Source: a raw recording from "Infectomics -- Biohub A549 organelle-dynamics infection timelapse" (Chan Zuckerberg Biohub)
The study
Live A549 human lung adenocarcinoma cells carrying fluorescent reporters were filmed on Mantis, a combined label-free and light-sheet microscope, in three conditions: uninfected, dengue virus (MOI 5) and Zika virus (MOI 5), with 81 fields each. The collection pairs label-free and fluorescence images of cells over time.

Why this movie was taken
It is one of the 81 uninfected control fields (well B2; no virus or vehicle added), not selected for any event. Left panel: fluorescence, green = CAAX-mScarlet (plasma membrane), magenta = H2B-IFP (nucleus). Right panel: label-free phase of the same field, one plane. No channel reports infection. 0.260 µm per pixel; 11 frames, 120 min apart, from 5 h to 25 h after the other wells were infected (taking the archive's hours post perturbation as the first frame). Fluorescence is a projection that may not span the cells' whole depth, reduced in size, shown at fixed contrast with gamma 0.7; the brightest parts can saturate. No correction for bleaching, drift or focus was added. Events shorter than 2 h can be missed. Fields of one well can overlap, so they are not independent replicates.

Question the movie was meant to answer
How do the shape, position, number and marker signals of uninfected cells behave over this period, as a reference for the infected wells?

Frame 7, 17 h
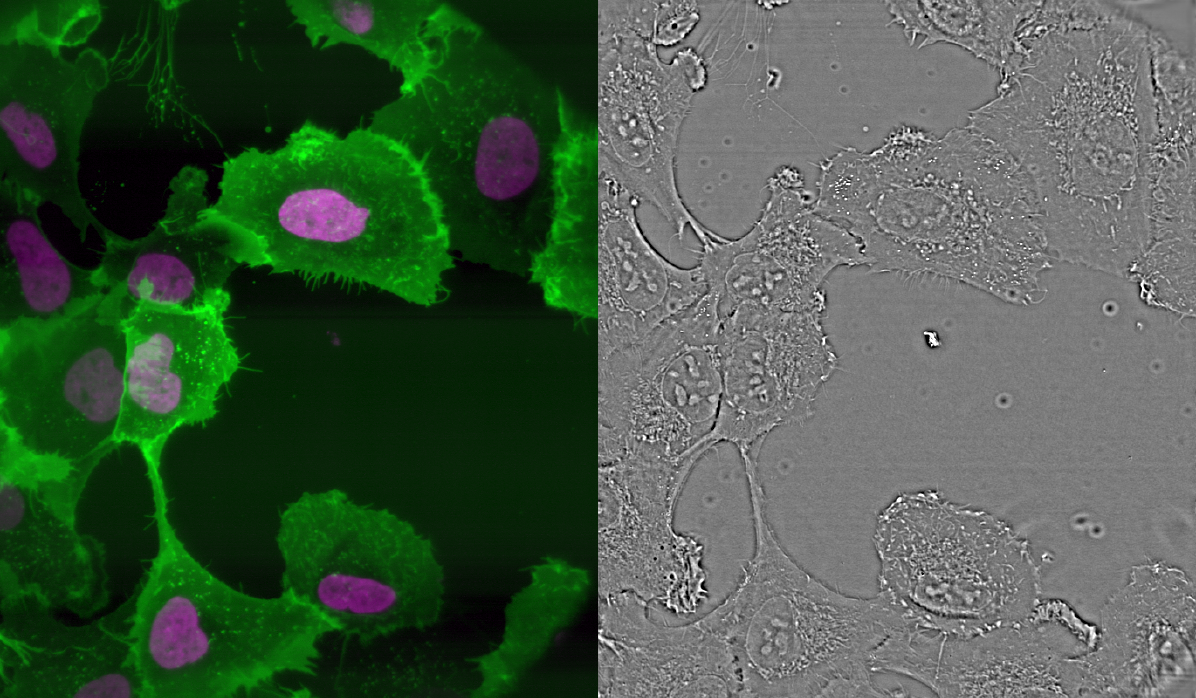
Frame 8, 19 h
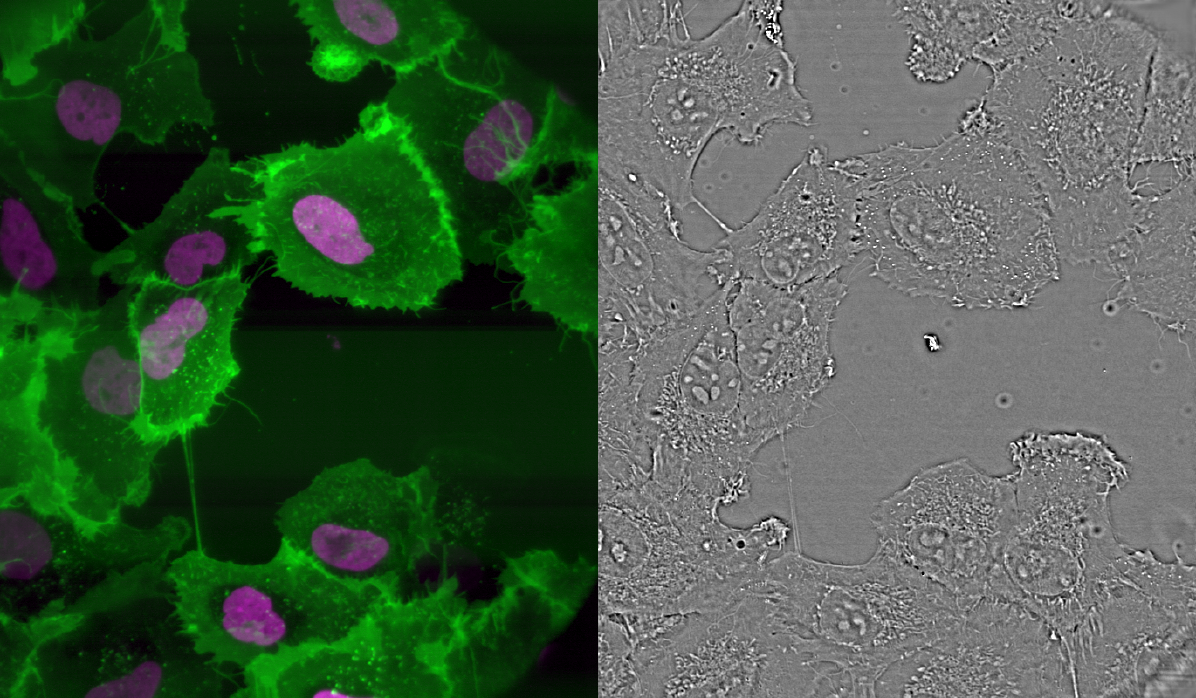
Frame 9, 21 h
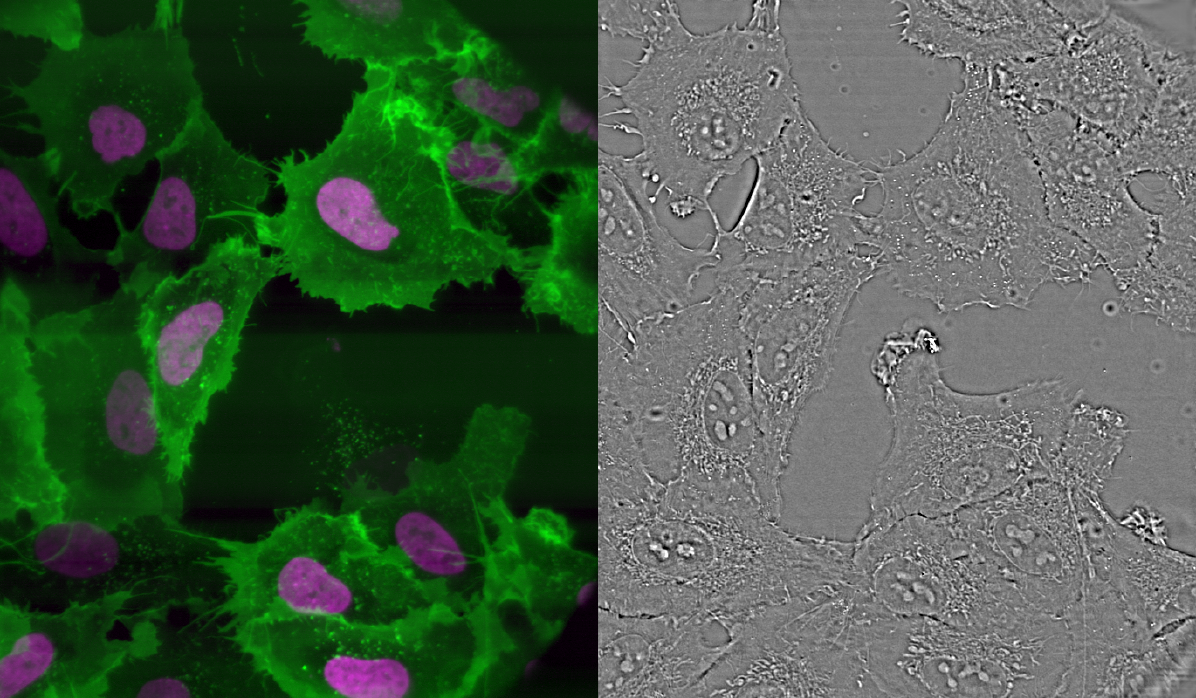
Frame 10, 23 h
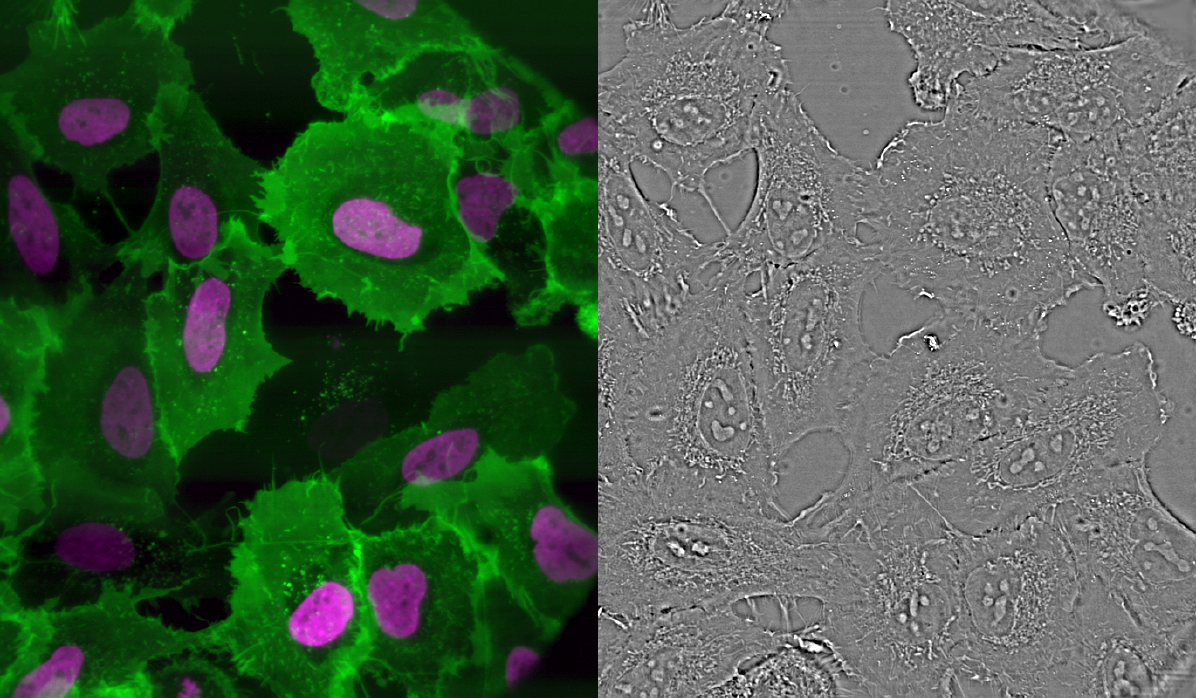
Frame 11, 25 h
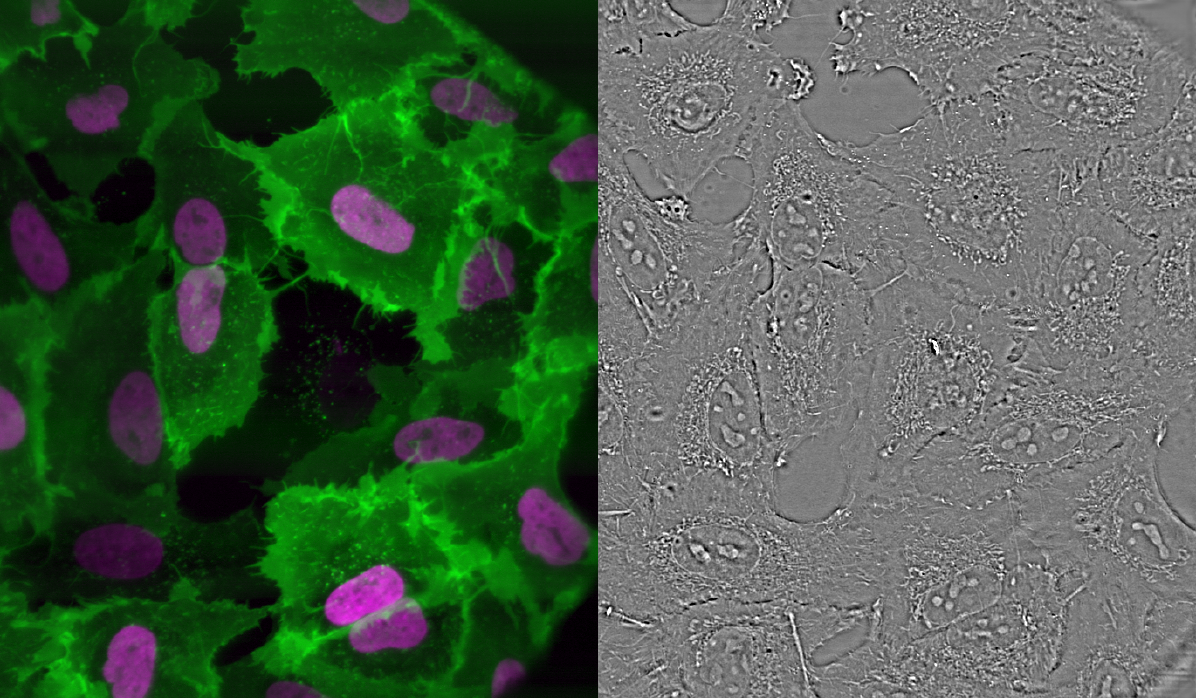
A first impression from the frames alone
A living cell carries CAAX puncta without a clear labelled plasma membrane; the puncta may be material taken from neighbours. Seen: phase shows a whole, ruffling, motile cell. The CAAX signal is confined to discrete puncta that travel with the cell, with almost no outline, and H2B is barely detectable. The notes proposed low expression of both reporters. Uniformly low expression should still give a faint edge as well as puncta, so the puncta-only pattern leaves another reading open. A reporter-negative cell may have swallowed CAAX-bearing membrane from neighbours (retraction fibres, migrasome-like beads, vesicles) and kept it in endosomes or lysosomes. Established: mScarlet tolerates fairly acidic compartments, so ingested label could remain visible. This would matter for infected wells, where puncta might be mistaken for a viral effect. The fixed display contrast may hide a weak membrane signal.

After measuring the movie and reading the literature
Dim reporter cell with bright specks
One crawling cell that seemed to carry only stray specks of membrane label actually has a faint labelled nucleus and, when it has open space around it, a faint labelled edge, so it is a weakly expressing reporter cell; its specks are probably its own lysosomes, but that was not tested directly.

What cannot be tested here comes first: there is no lysosome marker, no unlabelled A549 control, no mixed culture and no raw stack, so the identity of the specks stays inferred.

The finding concerns one cell in one of six movies. It is a healthy, crawling A549 cell whose membrane reporter appears as specks beside the nucleus that travel with it in 4 of 4 frames. The claim that it lacks other label is wrong. The far-red channel holds an oval nucleus in 4 of 4 frames, 12-14 units above its surround against field medians of 152-191. In the two frames with open medium around it, a weak CAAX band follows the phase ruffle, about 7-15 units above a background near 60; neighbours stand 100-140 above. In frames 10-11 crowding prevents that measurement. Both reporters are at roughly 6-10% of typical, so this is a low expresser and not a negative cell.

The specks have not dimmed with the membrane: 41-57 units, against peaks of 48-88 on brighter cells. In this cell they are also redder than CAAX membrane in 4 of 4 frames: far-red/green 0.024-0.048 against 0.008-0.014 in four membrane boxes. Three of four boxes on specks in brighter cells are redder too; the fourth is not. Unmodified donor membrane should keep the membrane ratio, so the result favours the cell's own granules, through autofluorescence or retained reporter, over transfer.

Other measurements pull back. Across 258 cell measurements speck-like peaks rise less than proportionally with membrane (slope 0.46), which would make dim cells look speckled, but folds and thresholds can flatten that slope, and far-red/green does not rise in the dimmest fifth. Two dim cells in a dengue field show only 0.013-0.016. A broad survey gave no such trend in the Zika field. I therefore do not claim that A549 cells in general carry such granules.

Data handling matters. Fixed contrast, gamma 0.7 and banded background hid the faint edge and created the apparent puncta-only pattern. A projection that omits part of the depth could also weaken the edge relative to the specks. Codec leakage is unlikely to make the far-red specks, because membrane of equal brightness leaks less. Two-hour sampling could miss uptake.

The nearest opened paper is PMC10085801: red proteins persist in lysosomes after their fusion partner is gone. PMC3931630 and PMC7221974 support the two granule mechanisms, and PMC9023195 the transfer rival. What is left is a single A549 example with its cause untested, and a practical warning: stretch contrast before reading specks in a dim cell as transfer or a viral effect. Parental A549 at the same settings would separate autofluorescence from retained reporter; a mixed culture would test transfer.

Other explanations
1. CAAX membrane taken from neighbours (about 0.1, on top of low expression). A reporter-negative recipient is excluded for this cell by its own nuclear H2B (4 of 4 frames). Against: puncta present when first seen; no uptake seen; far-red/green higher than donor membrane. For: such transfer is established; 2-h sampling could miss it; puncta are nearly as bright as in neighbours; uptake before frame 7 was not observable; autofluorescence of the recipient lysosome could redden acquired label.
2. Engulfed debris of a dead reporter cell carrying CAAX and H2B (about 0.05). For: two-colour puncta. Against: many small, even puncta; debris seen in main frame 5 is brighter and irregular.
3. Display, codec or crosstalk artefact (about 0.03 for the puncta). It does explain the apparently missing outline. Against for puncta: membrane structures as bright leak less into far-red in 4 of 4 boxes, and puncta travel with the cell.
4. Faint edge as thick-ruffle autofluorescence instead of CAAX: not excluded; the nuclear H2B does not depend on it.
5. Dying cell: ruffling, spreading and migration over 6 h speak against it.

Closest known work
Nearest: PMC10085801 (opened, passages). C. elegans lysosomal fusions: red FPs, mScarlet included, resist lysosomal acid and proteases; a cleaved tag can accumulate without the fusion protein; tag made before the promoter shuts off is still seen. Same: puncta can outlast the correctly placed pool. Differs: worm, lysosomal/secreted proteins, not CAAX. Left as new: only one A549 CAAX example, cause untested.
PMC3931630 (opened, passages): mCherry fusions cleaved and persistent in mammalian lysosomes. Differs: NPC2 and other lysosomal proteins; no dim-cell comparison.
PMC7221974 (opened, passages): lipofuscin granules excitable in yellow and red. Differs: keratinocytes and model solutions, not A549.
PMC9023195 (opened, passages): migrasomes taken up by neighbours, the basis of rival 1. Differs: no uptake seen here and the recipient has its own label.
PMC8771840, PMC2459160 (not opened; a check listing): lamellar bodies as lysosome-related organelles; possible identity of granules only.

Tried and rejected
First nucleus thresholds missed the dim nucleus; background-relative segmentation recovered it. In checks the frame 9 ruffle values (down to -218, and -25.8) and in a check the frame 8 row SD were invalid because bright neighbours lay in the boxes; replaced by the position grid of a check. A check, a blanket survey of green peaks, mixed puncta with membrane folds: far-red/green higher at low background in 5 of 6 movies, reversed or flat in the Zika field; not relied on. One dim-cell detector missed even the known cell and was discarded; its replacement found the cell in 4 of 4 frames plus false hits (rounded, dead or crowded cells). A check far-red values for several bright-cell boxes were dominated by nuclei and not used. A check gave no output; rerun as a check. In a check the base level for the dim cell (50 falling to 6) depends on banded background and is not used. Searches for A549 granule autofluorescence and CAAX-mScarlet puncta found nothing specific.

